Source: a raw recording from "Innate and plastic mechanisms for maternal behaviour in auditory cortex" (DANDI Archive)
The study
The authors imaged calcium in excitatory or inhibitory neurons of the auditory cortex of female mice while playing tones, recorded pup distress calls, or calls morphed in tempo. They ask how much cortical sensitivity to pup calls is innate, and how experience with pups and oxytocin shape it.

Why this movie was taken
It is one of many recordings made at successive stages (baseline, co-housing, first retrieval) to follow call responses. This C57BL/6 virgin female was co-housed with a mother and litter, tested for retrieval every 12 hours, and imaged when she had just begun retrieving pups. One grey panel shows in vivo two-photon imaging of a calcium indicator (not named) in excitatory neurons; a cell brightens as calcium rises with firing. Prototypical calls (51f, p26; most common interval between syllables) and a non-prototypical call (j21) were played, but sound times are not stored. The clip is raw frames 666-899 of 1220, at about 3.9 frames per second, 0 to 59.14 s. A 3-frame running mean (0.8 s) and slight smoothing blur fast changes; contrast is fixed, and motion and bleaching are uncorrected. Scale is not recorded; orientation may be rotated or mirrored. The excerpt was not chosen for its content and may be uneventful.

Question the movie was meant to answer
Which excitatory cells, if any, change brightness during the period of call playback, when, and how strongly?

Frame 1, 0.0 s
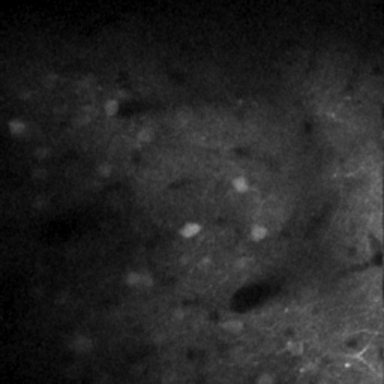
Excitatory neurons of the auditory cortex sit here in a felt of their own dendrites and axons, the neuropil, whose pooled indicator gives the diffuse glow. Blood vessels carry no indicator and probably account for the dark elongated gaps, while the thin branching processes toward one edge are probably dendrites. When such a neuron fires, voltage-gated channels admit calcium, the indicator brightens within a fraction of a second, and the signal decays over about a second or more as calcium is pumped out. Superficial excitatory cells in auditory cortex generally fire sparsely, so a call may recruit only a few of them.

The experiment asks which cells pup calls engage in a virgin female that has just begun retrieving, a stage when experience and oxytocin may be reshaping tuning to call tempo.

At this moment three neurons near the centre stand out, the leftmost brightest, while a dozen or so others are barely above neuropil. One frame cannot separate recent firing from high resting calcium or heavy indicator expression; the three somata look filled, with no clearly dark nucleus, which makes strong expression plausible. The dim neurons are probably quiet or slightly out of focus. Only changes against this starting level will reveal activity.

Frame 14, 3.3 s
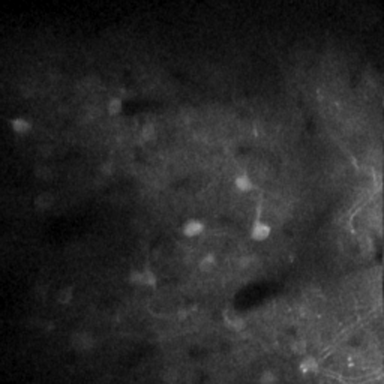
A neuron at the dim far-left margin probably fires first, and the rightmost of the three central neurons follows. The margin cell brightens by about half between 1.3 and 2.0 s while the central somata do not, so refocusing is an unlikely cause. The rightmost central soma dims until about 2.3 s, then rises by roughly two-thirds by 3.1 s and stays bright, while a process rising from it, probably its apical dendrite, becomes visible. Calcium entering the soma and dendrite together would fit back-propagating action potentials. The earlier dimming suggests its starting glow was partly residual calcium, so my expression-only reading fits this cell less well. The leftmost central neuron shows no such surge.

Other processes change too. The branching dendrite at the tissue edge fades by about 1.5 s, and by 3.3 s different fibres, a ring-shaped cell and a soma with bright puncta appear. This could be a population event, but from about 2 s the tissue slides sideways, so axial motion may also be bringing new structures into focus and could contribute even to the central neuron's rise. Without sound times, none of this can be tied to a call.

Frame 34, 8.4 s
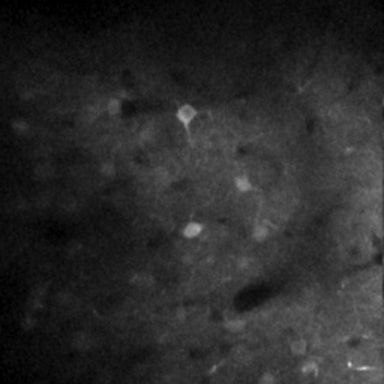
Another excitatory neuron, near the horizontal vessel, probably fires as the earlier ones recover. Its soma is barely detectable at 5.9 s, but by 6.7 s it has more than doubled and is bright along with a tapering dendrite and a side process. It climbs further through 8.4 s, which suggests repeated spikes rather than slow clearance alone. Its dark centre means the nucleus reports little calcium so far, either because it holds little indicator or because calcium has not yet reached it.

The rightmost central neuron's dendrite fades markedly by 5.1 s and its soma declines through 8.4 s, as expected when calcium is pumped out after a burst. The middle neuron changes little while its neighbours rise and fall, which favours firing over axial motion for them. The leftmost neuron gains about a fifth between 6 and 8.4 s.

The punctate soma near the lower edge peaks around 4.1 s at about twice its starting level, and a small neuron on the dim lower left also brightens then. Several cells therefore rise close to the central burst rather than strictly taking turns. The tissue is displaced furthest near 5 s, by about a third of a soma, so axial motion may exaggerate these rises and the edge fibres that flare around 5.9–6.7 s. Any link to calls remains unknown.

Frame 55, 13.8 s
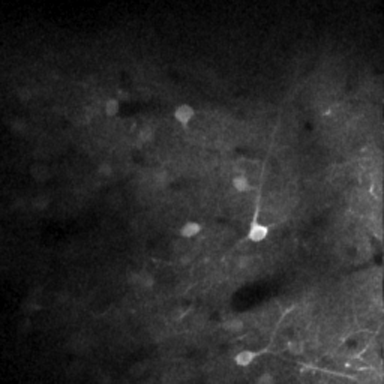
The rightmost central neuron fires again, far more strongly than at 2.8 s. It sinks almost into the neuropil by 12.8 s, then within about a second becomes the brightest cell in view, with a long apical dendrite and finer basal processes lit along with the soma. That shape identifies it as a pyramidal cell, and calcium throughout its arbor fits a burst of back-propagating spikes. Its neighbours and the vessel keep their outlines, making a focus change unlikely. Its centre is paler than its rim during this rise, although the soma looked evenly filled before, so calcium may reach the nucleus after the cytoplasm.

The neuron by the horizontal vessel steps up to its peak near 9.2 s as the neuropil brightens by about 15% and the middle and leftmost neurons rise modestly. Neuropil pools many axons and dendrites (PMC5519560), so shared activity is possible, though the large vessel narrows then and a small depth shift may add to it. The cell then loses dendritic signal and dims while its dark centre fills.

Near the lower tissue edge, another neuron emerges as a ring by 12.8 s and lights its own forked dendrite by 13.8 s. A separate branching dendrite nearer the edge, visible at the start, flares at 12.3–13.3 s and is fading by then. Shared input is possible, but coincidence remains likely.

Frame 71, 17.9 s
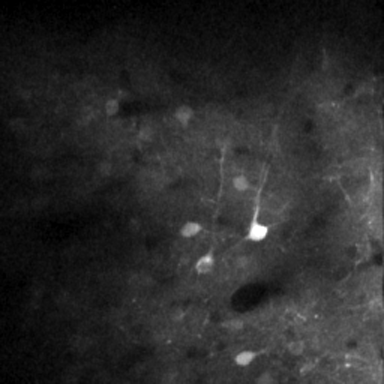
The central pyramidal cell bursts again before clearing the calcium from its last burst, and a second pyramidal cell joins it. The central soma dims until about 16.6 s, then rises to its brightest level yet by 17.9 s. Over that same second, a nearly invisible neighbour toward the large vessel lights up as a ring with a long dendrite parallel to the central cell's. Shared input could recruit both, and the neuropil brightens by about a tenth with them, but one coincidence does not establish it.

The neuron near the lower edge peaks around 14.6–15.1 s with its branches lit, then loses its dendritic signal before its soma, probably because thin dendrites clear calcium faster.

The central and lower somata look rimmed early in their bursts but filled later, even while dimming. Calcium therefore probably reaches an indicator-containing nucleus late, though a small focus shift could contribute. The leftmost neuron stays steady.

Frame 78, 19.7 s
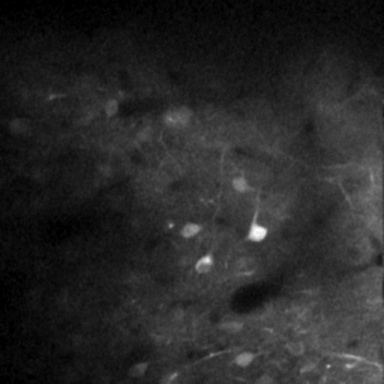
Both pyramidal cells are probably moving from spiking into recovery while two dimmer neurons become active. The central cell's soma dims only slightly while its apical dendrite loses its distal branches and shortens to a stump by 19.7 s. The second cell's soma stays bright as its long dendrite fades. Thin dendrites, with more membrane per volume, would clear calcium faster, as suggested for the lower cell, whose soma continues to dim.

From about 18.2 s, a dim neuron at the lower edge doubles within half a second and then holds, and a blurred neuron beside the fading cell at the horizontal vessel doubles by 19.2 s. A long curved process near the lower edge, a bright spot beside the leftmost neuron and a thin fibre near the upper cells also come into view. The abrupt somatic rises fit firing better than slow drift, especially as the soma at the end of the horizontal vessel keeps its brightness. The large vessel's gap lengthens slightly, however, so part of the dendritic loss may be defocus.

The second soma keeps a bright cap and rim around a dimmer interior about two seconds on, so late nuclear filling does not hold visibly for every cell.

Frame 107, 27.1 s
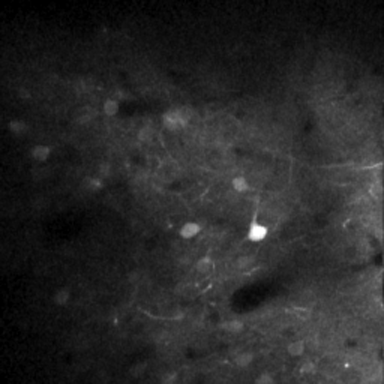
The central pyramidal cell fires another burst before clearing the last one, so calcium accumulates in its soma. The soma dims until about 21.0 s; by 22.3 s it is brighter than before, with its apical dendrite and basal processes lit, as back-propagating spikes would produce. The thin processes fade within a second or two while the soma stays near the display's ceiling through 27.1 s, so slow clearance or continued spiking both remain possible.

The second pyramidal cell does not join this time and dims to a faint disc. A far-left neuron does: it starts rising at about 22.0 s and roughly triples by 23.3 s as the neuropil brightens slightly, so shared input may now reach a different partner. Its neighbour at the far-left margin had already doubled between 19.7 and 21.0 s. A third dim neuron, on the lower left with a short process, peaks near 24 s and fades by 27.1 s, while the other two persist. The blurred neuron beside the horizontal vessel rises again around 26.1–26.9 s.

The long curved process near the lower edge fades by 24.6 s although the vessel stays elongated, so transient dendritic calcium explains it better than axial motion. New fibres light up near the second cell at 27.1 s, source unknown.

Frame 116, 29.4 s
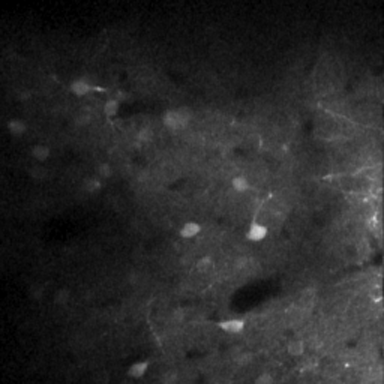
Several excitatory neurons probably become active within about a second and a half, while the central pyramidal cell recovers. A neuron at the lower edge, weakly active near 18.5 s, rises from about 27.6 s. By 28.7 s the dim soma just below the large vessel is bright with a tapering process, and an upper-left neuron and its bright process appear beyond the horizontal vessel. Shared input could recruit them, although the onsets are staggered, the neuropil shows no clear rise with them, and no call time is available.

The central soma declines steadily from the display's ceiling, which favours calcium clearance over continued spiking.

By 29.2 s its straight dendrite gives way to a curved one ending in a bright spot, and different fibres flare along the right edge. A dendrite cannot reroute this fast, so a focus shift has probably exposed another segment or process. The lower two neurons brighten before this change, so firing remains their likelier explanation, while the right-edge flare could be activity, refocusing or both.

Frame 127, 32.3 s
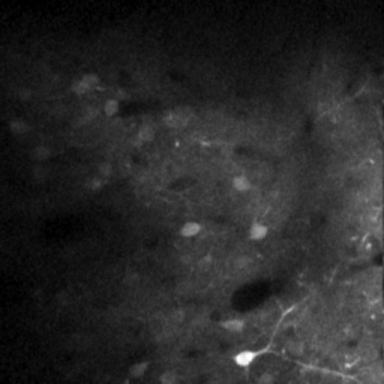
The lower-edge neuron that burst near 14 s probably fires a second, stronger and more sustained burst while most cells active around 28.7 s recover. It emerges as a faint ring by 30.5 s and climbs for nearly two seconds to become the brightest cell in view, with the same forked dendrite and second long process lit as before. Such a slow climb fits spikes adding calcium faster than it is cleared. Its ring-to-filled change repeats the one in its first burst and adds support for late nuclear filling, though the display ceiling could mask a dimmer nucleus.

The neurons below the large vessel and at the lower edge fade, as does the central cell, while the leftmost stays steady. The upper-left soma peaks later, near 30.2 s, before fading. This burst therefore extends the staggered activity rather than joining one synchronous event.

The central cell's curved process gives way to a short straight segment again, so focus has probably drifted partly back. The vessel's nearly stable outline makes drift alone an unlikely cause of the lower-edge cell's surge.

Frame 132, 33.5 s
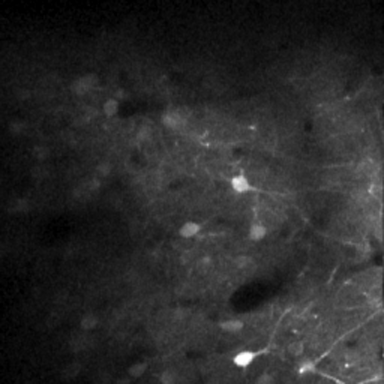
The middle of the three central neurons probably fires a burst, its first clear event. Its soma starts brightening around 33.0 s and is still climbing at 33.5 s, with an upward stub and a long lateral dendrite lit together, as spikes propagating back into the dendrites would produce. The central pyramidal cell keeps dimming, so its recovery overlaps this burst.

The punctate soma near the lower edge, last bright near 4 s, also rises from about 33.2 s with long processes in two directions, and a dim lower-left neuron more than doubles over the same second. Shared input is possible, but the tissue refocuses at the same time: the vessel gap lengthens and right-edge fibres are replaced. Refocusing may explain part of these appearances, but less readily the middle soma's continued rise.

The punctate soma lies along the second process of the lower-edge burster, but that process joins the burster's own dendrite and also lit with it near 14 s, when the punctate soma stayed much dimmer, so I still assign it to the burster. The burster's soma stays near the display ceiling as its forked dendrite fades, through calcium clearance, defocus or both. The process between the middle and central somata could belong to either cell.

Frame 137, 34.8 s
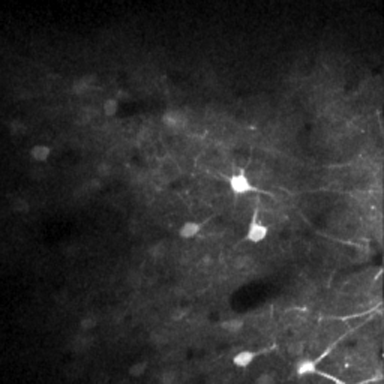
The central pyramidal cell fires again, about a second after the middle neuron began its burst, so their activity now overlaps. The central soma fades until about 34.1 s, then climbs through 34.8 s with a thick apical dendrite and a basal process lit, as back-propagating spikes would produce. Its bright rim and paler interior return on this rise, again fitting calcium that reaches the nucleus late. The thick dendrite brightens with this soma, so at least the lower part of the process I could not assign belongs to the central cell.

The middle soma reaches the display ceiling and its finer dendrites appear, probably through continued spiking. The far-left neuron that rose near 22 s more than doubles from about 34.1 s, once more together with the central cell. The second lower-edge neuron strengthens with its branches while the first fades as calcium clears.

The neuropil brightens by about 17%, and the leftmost central soma gains nearly a third since 32.8 s, so it is not simply a silent cell. Staggered recruitment by shared input now looks more plausible, but a call link cannot be tested. Some fibres swap, suggesting slight refocusing, yet the vessel and the soma at the end of the horizontal vessel stay steady, so defocus cannot easily explain these surges.

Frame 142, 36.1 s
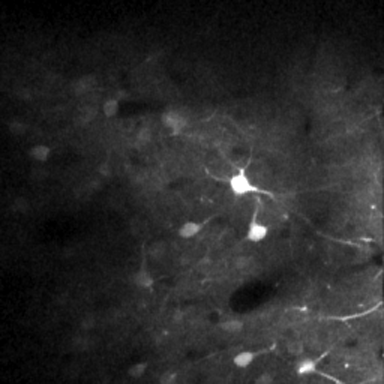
The middle neuron keeps its calcium high, probably through continued spiking, while the central pyramidal cell passes its peak. The middle soma stays at the display ceiling, so further firing there would be hidden, but its lateral dendrite is thicker and brighter by 36.1 s. Its upward stub now forks, and a curved process replaces the straighter ones on its left. Such a swap points to a slight focus shift around 35.3 s, so the clearer arbor is not all new calcium.

The central soma fills in by about 35.3–35.6 s as its rim fades and its apical dendrite thins. This again fits calcium reaching the nucleus late while the dendrite clears, though refocusing could mimic both.

A dim, pyramidal-shaped neuron below the leftmost soma more than doubles between about 34.8 and 35.6 s, with an upright process and a fine side process, and then holds. So fast a rise fits firing better than drift alone, although the focus shift overlaps it. The second lower-edge neuron loses its upper branch and the far-left one dims slightly, while the leftmost changes little.

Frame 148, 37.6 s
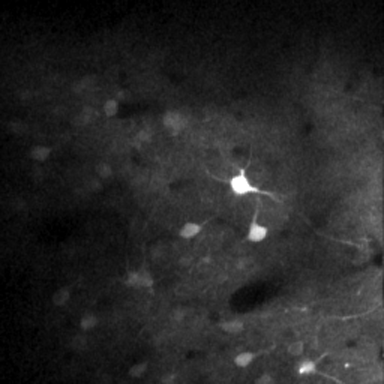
The recent bursts are probably winding down, with calcium being cleared from thin dendrites before somata, while a few dim neurons on the lower left become active. The middle neuron's soma still sits at the display ceiling, so its dendrites are the better readout: its left process and upper fork fade steadily, and the lateral dendrite thins to a faint split tip. That suggests its firing has waned, so the continued spiking I inferred at 36.1 s probably did not last. The central pyramidal cell's soma dims evenly while its apical dendrite weakens, with no new burst. Both lower-edge neurons and the fibres near that edge also decline.

On the lower left, two dim somata nearly double between 36.1 and 37.1 s, one of them for the second time since 33 s. Rises this quick fit firing better than slow drift. A second soma with an upright process also appears beside the pyramidal-shaped neuron by 37.4 s, but more gradually. That slower change, with the longer vessel gap and the loss of bright spots near the right edge, suggests some refocusing, which may also exaggerate the fading. The leftmost soma stays steady.

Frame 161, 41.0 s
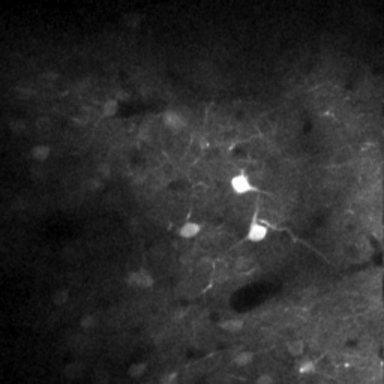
The central pyramidal cell probably begins another burst at the very end, amid a wider flare of fine processes. Its soma dims until about 40.2–40.5 s, then brightens steeply by 41.0 s with a stronger apical dendrite and a basal process, as back-propagating spikes would produce. A winding process beside it appears earlier, from about 39.4 s, and brightens while the soma is still dim, so it probably belongs to another cell or reflects refocusing.

By 41.0 s many thin fibres light up above the middle neuron and the neuropil brightens by about 15%. The leftmost soma gains about a fifth and the far-left neuron starts to rise, for the third time alongside the central cell. Dendrites or axons of cells outside this plane may be active with them, perhaps through shared input, but no call time can test that.

Focus does shift around 39 s, when the leftmost neuron's oblique process gives way to an upright one; this may also help the pyramidal-shaped cell's upright processes vanish. The two lower-left somata that rose near 37 s instead fade gradually, as cleared calcium would. The middle neuron's dendrites keep fading, consistent with waning firing plus some defocus; its saturated soma cannot show recovery.

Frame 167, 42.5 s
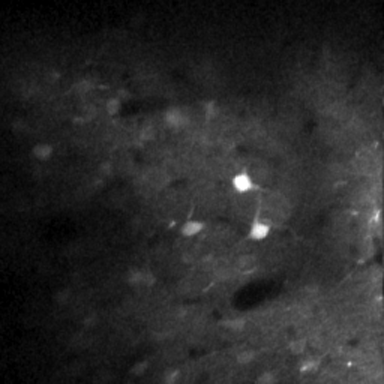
The central pyramidal cell's renewed burst is brief but not weak: its soma climbs back to the display ceiling by 41.2 s, holds to about 41.7 s, then dims. Because the ceiling hides its peak, it cannot be ranked against the strongest earlier bursts. Its apical dendrite and basal process weaken too, as expected when spiking stops and thin branches clear calcium first. The far-left neuron reaches about one and a half times its earlier level by 41.2 s and fades slowly.

The fine-fibre flare above the middle neuron also ends. A straight oblique process joins it by about 41.2 s and stays visible to 41.7 s, but nearly all these fibres are gone by 42.5 s as the neuropil falls back. That fits brief activity in dendrites or axons, many from cells outside this plane. The winding process, however, holds until 42.0 s and then fades sharply as the tissue begins to slide and the leftmost soma flattens, so refocusing probably contributes to the late losses.

Bright spots near the right edge strengthen from about 42.0 s, through local activity, refocusing or both. The middle soma remains at the display ceiling while its lateral dendrite shortens, giving no sign of a new burst.

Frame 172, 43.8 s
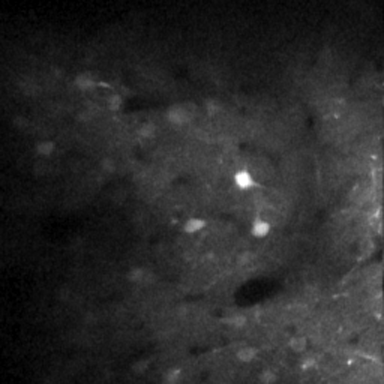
The central pyramidal cell returns to recovery after its brief burst, with no new spiking apparent. Its soma dims steadily from 42.5 to 43.8 s while its apical dendrite shrinks to a faint stub and its basal process disappears, as expected if pumps clear calcium faster from thin branches. The middle neuron's saturated core shrinks slightly and its upward stub fades, a tentative first sign that its soma is recovering too.

Defocus probably exaggerates both declines, because the tissue slides sideways by about a quarter of a soma by 43.5 s. The leftmost soma keeps its brightness, yet its upright process is gone by about 43.5 s, its neighbouring bright spot dims, and short fibres near the large vessel vanish. At the right edge, the spots that had strengthened fade by 43.3 s and a different, upright fibre replaces them by 43.8 s, so refocusing now explains that change better than a local burst.

The upper-left neuron's process brightens gradually from about 43.0 s, with its soma only slightly clearer; weak firing or the same focus shift could account for it.

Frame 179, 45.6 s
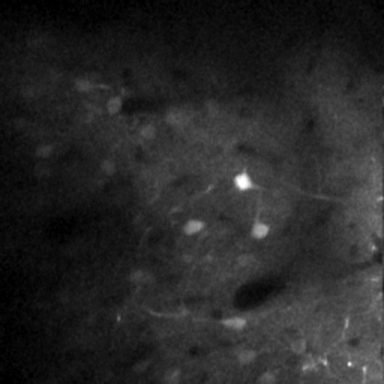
The neuron just below the large vessel probably fires a short burst, its second clear rise since 28.7 s. Its soma brightens from about 44.0 s to a peak near 44.5 s, then eases off by 45.6 s, while a long process reaching to its left becomes visible by 45.1 s. The soma's quick rise and partial fall fit spiking and clearance, but the process may be lit by calcium, brought into focus, or both.

Focus clearly shifts over the same second. The central cell's apical dendrite reappears as a thin line while its soma keeps dimming, the leftmost soma rounds up as its neighbouring spot vanishes, and lower-edge fibres are replaced. A long fibre in line with the middle neuron's lateral dendrite, and another on its left, appear while that soma's saturated core shrinks, so refocusing explains them better than a new burst. The core's continued shrinkage strengthens the case that the middle neuron is recovering.

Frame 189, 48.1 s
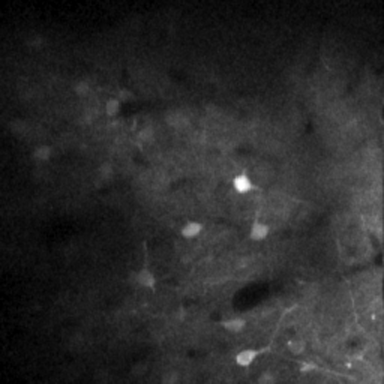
The lower-edge neuron that burst near 14 and 32 s probably fires a third, weaker burst as the cell just below the large vessel recovers. Its dim soma was already in the plane at 45.6 s; it brightens gradually from about 46.6 s, then sharply by 48.1 s. Its forked dendrite, faint at 47.6 s, lights up with it, as back-propagating spikes would produce. Because the soma was visible beforehand, refocusing alone explains this rise poorly. Meanwhile the cell below the vessel loses its long process by 46.9 s and its soma keeps dimming, which fits clearance and makes calcium, rather than focus alone, a likelier source of that process's earlier glow.

The central pyramidal cell dims slightly further, with no new burst. The far-left neuron nonetheless starts to rise at about 47.5 s, so its activity is not tied strictly to the central cell's. The middle neuron's core no longer shrinks and looks slightly larger by 48.1 s, so the recovery I inferred is uncertain.

The pyramidal-shaped neuron below the leftmost soma roughly doubles between 46.6 and 48.1 s with its upright process. The neuropil also brightens by about a tenth, which favours activity, but the large vessel narrows at the same time, so refocusing may contribute to these rises.

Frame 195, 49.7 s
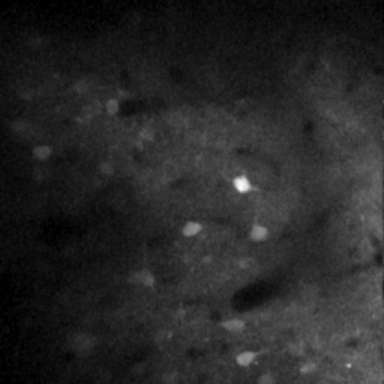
The lower-edge neuron's third burst was brief, and it is now recovering. Its soma is brightest around 48.1–48.4 s and then dims steadily. Its long dendrite is already weak at 48.6 s and nearly gone by 48.9 s, leaving a short stub. That order again fits faster calcium clearance from thin branches, but the large vessel's gap lengthens over the same second, so defocus probably hastens the dendritic loss. The far-left neuron peaks slightly later, around 48.6–49.2 s, at about twice its level near 46.5 s.

Refocusing also best explains the fibres near the right edge. The long fibre breaks up while an upright segment above it and crosswise fibres below it appear around 48.6–48.9 s, and most of these fade by 49.7 s without any nearby soma rising. Brief activity in them remains possible.

The middle neuron's soma now slips slightly below the display ceiling, which favours recovery over the reversal I suspected at 48.1 s. Its upward stub gives way to an oblique process, however, so focus contributes. The central cell's apical dendrite also fades while its soma dims only slightly, and the leftmost soma falls back by about a sixth as the neuropil does.

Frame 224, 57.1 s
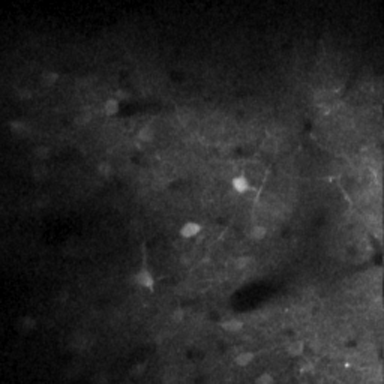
The pyramidal-shaped neuron below the leftmost soma probably fires a burst while the cells active earlier recover. Its dim soma, already in the plane at 49.7 s, nearly doubles between about 54.0 and 55.0 s with its upright dendrite and a fine side process, and stays lit to 57.1 s. The vessel outline changes little, so firing explains this cell better than focus drift, and the prolonged plateau suggests repeated spikes.

The middle neuron's soma falls from near the display ceiling, confirming recovery, although it pauses between about 53.5 and 56.6 s. Its decay time constant of roughly 8 s is about twice that of the central cell or the lower-edge burster, too slow for typical clearance here; scattered spikes, as the pause hints, or strong buffering by abundant indicator may prolong it. The central soma fades to a faint disc. A small upper-left neuron more than doubles between 51.0 and 52.7 s, then wanes.

From 55.8 s beaded fibres flare near the right edge, and by 57.1 s a straight dendrite lights up above the still-dim central soma. Without somatic rise, it may belong to a deeper cell or have come into focus.

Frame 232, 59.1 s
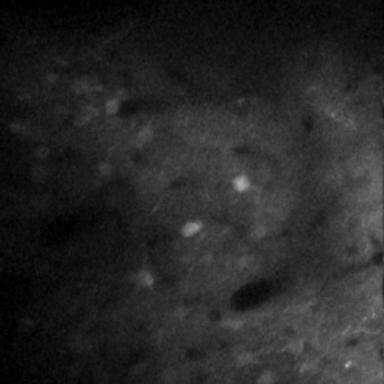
The pyramidal-shaped neuron below the leftmost soma probably recovers from its burst as the tissue also shifts slightly in depth. Its upright dendrite thins from about 57.9 s and is nearly gone by 59.1 s, while its soma dims but remains visible, consistent with faster dendritic clearance. The leftmost soma dims slightly and elongates over the same period, so defocus probably exaggerates the decline.

The straight dendrite above the central soma fades by 58.4 s without any somatic rise, so the central pyramidal cell shows no new burst. The beaded right-edge fibres give way to an oblique one by 58.1 s, and other fibres appear at upper left and lower right; refocusing, brief local activity or both could explain these. The middle soma dims a little further.

Overall, about fifteen excitatory neurons brightened at least once, mostly in staggered fashion but sometimes together as the neuropil rose, the central cell most often. Without sound times none of it can be called a pup-call response.

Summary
Excitatory neurons admit calcium when they spike, and the indicator reports its entry and slower removal. Here, about fifteen neurons brightened at least once, in a partly staggered, partly overlapping sequence, while others stayed dim. The central pyramidal cell probably fired most often: around 2.8, 13.8, 17.9, 22.3, 34.8 and 41.0 s. One lower-edge neuron burst three times, near 14, 32 and 48 s, and a far-left neuron rose four times, the first three (22, 34.5, 41 s) with the central cell. Soma and dendrites usually brightened together, as back-propagating spikes would produce, and the dendrites faded first. Recruitment was broadest around 33–35 s, when the middle neuron, a second lower-edge cell, the central cell and several dimmer ones rose. Neuropil also brightened by about 8–17% near 9, 18, 22, 35, 41 and 48 s, and cell onsets tended to cluster with these rises. By 59.1 s the central soma had sunk nearly into the neuropil, below its starting level. Sideways slips near 5 and 43 s and small focus shifts make many fibre changes ambiguous.

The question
The movie answers this partly. It shows which cells change and when, but not whether calls cause the changes, because sound times are missing. The clearest changes are the central cell's rise from near-neuropil at 12.8 s to the brightest cell in view at 13.8 s, the second pyramidal cell's threefold rise by 18 s, the lower-edge burst at 30.5–32.8 s and the middle neuron's rise at 33.0–34.8 s. The strongest somata reach the display ceiling, so their peaks, including the central cell's at 41 s, cannot be ranked. The leftmost soma varies by up to about a third, mostly with the neuropil. Preference for prototypical calls cannot be judged.

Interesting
First, the middle neuron stays bright for over 20 s after its 33.0 s burst, decaying with a time constant near 8 s against 3–5 s in most other cells. It decays slowly in another recording of the same field too, so this looks like a property of the cell. Sparse spiking or buffering by abundant indicator could cause it; cell-attached recording during imaging would separate them.

Second, the central cell and all three bursts of one lower-edge neuron begin rimmed and fill within about a second. Calcium may reach the nucleus late, where it could influence transcription. In hippocampal neurons the nuclear envelope itself adds no measurable delay (PMC1950097), so buffered diffusion or indicator kinetics are likelier causes. Confidence is moderate, since the second pyramidal cell kept its dim interior. A nucleus-targeted indicator would test it.

Third, some cells pair up: the central and far-left cells, and the middle and second lower-edge cells. Both pairs also rise together once in the other recording of this field. Shared input is plausible, but neuropil rises of this kind also occur in this mouse's pup-naive baseline, so calls to a retriever are not required. Aligning motion-corrected traces to logged sounds, with silent controls, would test it.

